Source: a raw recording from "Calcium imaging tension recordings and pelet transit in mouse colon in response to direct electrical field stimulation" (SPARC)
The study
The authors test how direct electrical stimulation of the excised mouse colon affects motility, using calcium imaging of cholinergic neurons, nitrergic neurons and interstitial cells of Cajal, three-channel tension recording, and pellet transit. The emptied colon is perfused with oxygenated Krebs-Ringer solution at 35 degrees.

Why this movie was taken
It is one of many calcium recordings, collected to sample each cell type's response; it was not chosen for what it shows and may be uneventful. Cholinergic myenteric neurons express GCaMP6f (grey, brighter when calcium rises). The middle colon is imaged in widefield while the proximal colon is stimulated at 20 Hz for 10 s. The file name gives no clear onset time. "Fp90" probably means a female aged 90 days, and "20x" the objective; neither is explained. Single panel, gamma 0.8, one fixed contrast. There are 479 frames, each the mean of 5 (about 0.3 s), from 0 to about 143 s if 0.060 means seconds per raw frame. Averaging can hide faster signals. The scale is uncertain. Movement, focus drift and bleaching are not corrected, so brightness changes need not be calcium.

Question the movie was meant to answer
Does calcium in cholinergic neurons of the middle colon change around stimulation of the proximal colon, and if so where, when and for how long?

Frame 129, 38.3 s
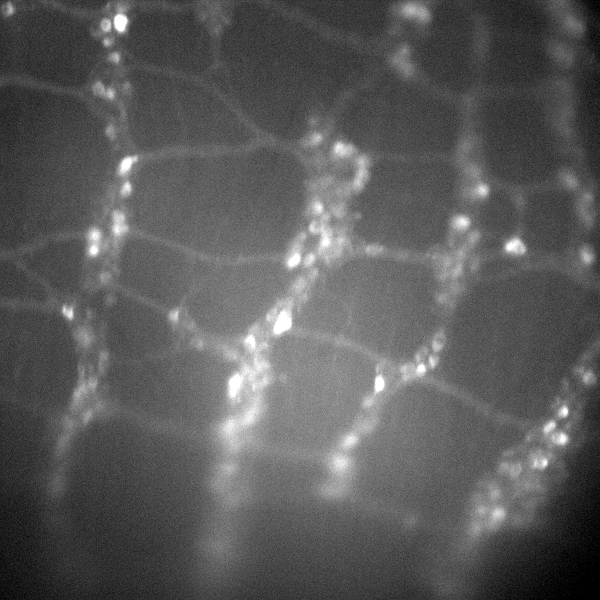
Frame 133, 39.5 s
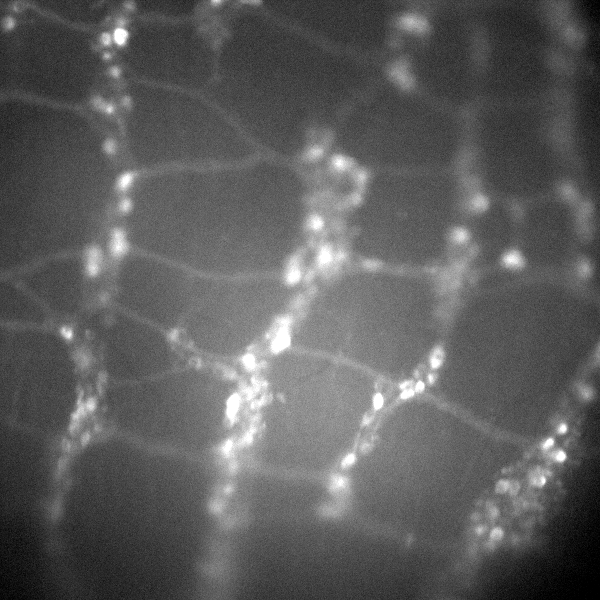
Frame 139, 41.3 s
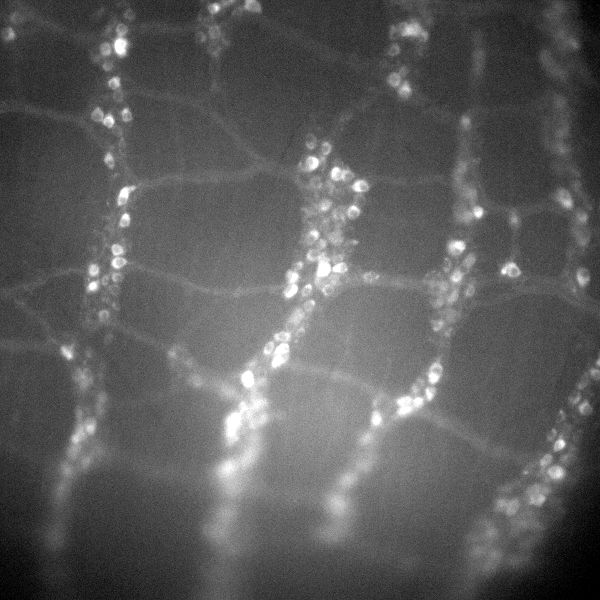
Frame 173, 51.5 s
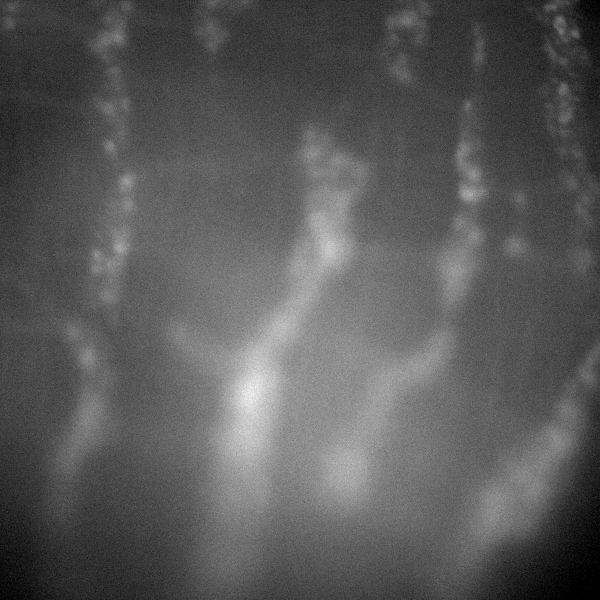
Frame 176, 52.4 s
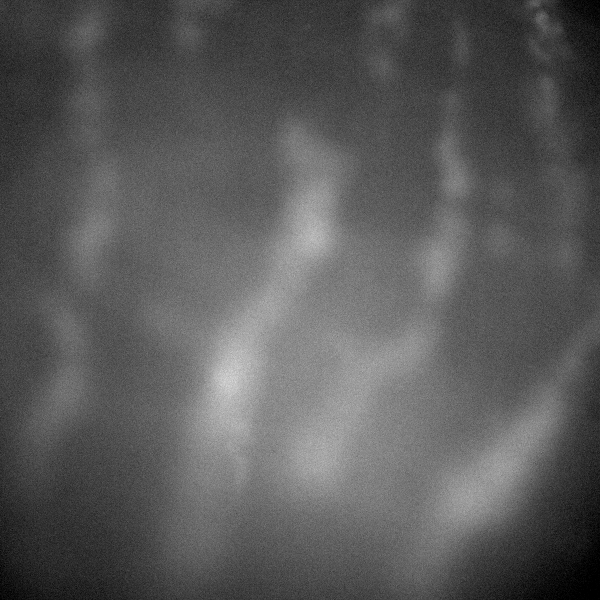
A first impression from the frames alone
The 4.5 s muscle rhythm stops and the wall is held long while cholinergic neurons are active. Strokes of 6-12% every 4.5 s end with the one at 35.0 s. The stroke due near 39.6 s is missed, the wall stays about 7% longer than at the start, and only a 1-2% ripple remains until about 50.3 s. Excitatory motor neurons belong to the labelled class, so silence of the muscle during their network's activity is notable. It is probably explained by cholinergic interneurons driving inhibitory motor neurons, which this sensor cannot show. Passive pull from a contracting proximal colon could also hold the wall long.

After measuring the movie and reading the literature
Stimulated colon wall stops squeezing, then contracts
In this recording the middle of a mouse colon stopped its 4.5-second squeezes and lay about 9% longer than at the start for about eight seconds around stimulation of its upper end, while its cholinergic nerve cells were active, and then contracted strongly; two of five other recordings show the pause, but none shows the extra length.

The tests that would establish a cause, local tension with inhibitory blockers and neurons, muscle and interstitial cells in one field, cannot be run on these data. Stimulus time is also unmarked and is inferred from neural onset.

What is seen: the resting middle colon squeezes by 6-12% along the ganglion axis every 4.54 +/- 0.19 s until 35.1 s. Cholinergic brightness rises at 37.2 s. The stroke due near 39.6 s is absent; the wall lengthens to 1.09 of its starting length, against 1.04 for ordinary relaxed peaks, and holds until shortening begins at 50.4 s. No window outside the event is as quiet in length. Separate fits of three regions all stretch while longitudinal scale falls about 1%. The first reader's observation stands, except that the hold begins about 1 s after calcium, not at frame 118, and the ripple has no measurable period. Averaging five raw frames cannot erase strokes it shows elsewhere, but widefield projection of a tilted, sliding wall may add to the stretch (length-position r = 0.54).

How far it repeats: strokes stop in 3 of 6 movies, main plus nNOS 21_0216 and Kit 21_0210. Two movies cannot test it, and Kit 22_0518 speaks against it, with no clear hold and early contraction. Extra lengthening is seen in the main movie only.

Preferred cause, inferred: descending inhibition. Nitrergic brightness jumps near 36.5-37 s in 2 of 2 nNOS movies, one of them almost motionless, and motion in the other falls eightfold. The route through cholinergic interneurons is untested. Passive pull remains possible because the wall slides 65 px, although longitudinal scale falls rather than rises. Cholinergic signal also declines strongly during the hold, so the two overlap without tracking each other.

Pacemaker: in Kit 21_0210 three interstitial-cell bursts, 4.2 s apart and of normal height, fall in the nearly still window. This is 1 of 2 Kit movies, with unknown cell class, slightly longer intervals than before, and an unchanged weak burst-to-movement correlation. It is a lead, not a demonstration.

The nearest paper opened, PMC11937701, already states that proximal stimulation gives a pan-colonic relaxation for the length of the stimulus, with nitrergic and cholinergic neurons active and contraction just after it in 11 of 16 cases. What is left is the measured lengthening (one movie), the arrest of phasic strokes (three of six) and the interstitial-cell lead (one of two). PMC9170151, on inhibition-driven poststimulus contractions, was seen only as a citation and may be closer. The finding is real, but mostly a known inhibitory response seen as wall length.

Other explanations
1. Passive pull by the contracting proximal colon (about 0.15 as main cause). For: the wall slides 65 px and extra lengthening is in the main movie only. Against: axial scale fell about 1% where an axial pull predicts a rise; pull does not obviously stop strokes. Not excluded, because no force was recorded.
2. Pacemaker arrest (0.1). For: it would stop strokes; ICC were not imaged in the main movie. Against: ICC bursts continue in 2 of 2 Kit movies before contraction (intervals 4.2 s and 4.75-5 s), though those intervals are slightly longer than before (3.9-4.2 and 4.25-4.5 s), so a small slowing is possible. Intramuscular ICC could still be suppressed.
3. Tilt or tracking artefact for the extra length (0.15 as a sizeable part; below 0.05 for the missing stroke). Three regional fits and two references speak against it; the length-position correlation speaks for some share.
4. Sustained circular contraction hiding strokes (0.03): the wall is longer than at ordinary relaxation. Longitudinal muscle may shorten by about 1%.

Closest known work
Nearest opened: PMC11937701. Same: preparation, stimulus, relaxation for the stimulus, cholinergic and nitrergic activity, later contraction. Left as new: the size of the lengthening (1 movie), the arrest of phasic strokes (3 of 6 movies), and continuing ICC bursts in a still wall (1 of 2 Kit movies).
PMC6416298 (opened at passages): nitrergic tone suppresses intramuscular ICC calcium and contractions in proximal colon; tonic and drug-based, not evoked.
PMC7806270 (opened at passages): submucosal ICC pace colonic muscle at about 15 per min; no evoked inhibition in the passages read.
PMC12834056 (opened at passages): multilayer ICC imaging; no EFS result found.
PMC7817771 (abstract only): neural, NO-dependent clustering of myogenic contractions in small intestine.
PMC9170151 (Koh 2022; not opened, seen as a reference): inhibition-driven poststimulus contractions originating in ICC; by its title possibly closer than any paper opened.

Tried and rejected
- A persisting 4.5 s ripple: two cycles, length and position disagree.
- y-position as the test of quiet: not uniquely quiet in the main movie.
- ICC-to-movement correlation in Kit 21_0210: 0.3 before, 0.3 in the hold, 0.17 later; it does not demonstrate uncoupling.
- Repeat in ChAT 21_0126: no clear 4.5 s rhythm to lose; its quietest windows are at 15 and 113 s, not in the hold.
- Repeat in nNOS 20_0610: almost no motion before stimulation.
- Repeat in Kit 22_0518: no clear hold.
- Could averaging, projection or excerpting make it? Averaging five raw frames (0.3 s) can hide fast oscillations, but the same averaging shows 4.5 s strokes before and after, so it cannot erase them. Gamma and fixed contrast do not alter geometry. Widefield projection of a tilted wall could add to apparent stretch. The excerpt has one stimulus, so the event cannot be repeated within it.
- One plotting run gave no figure.

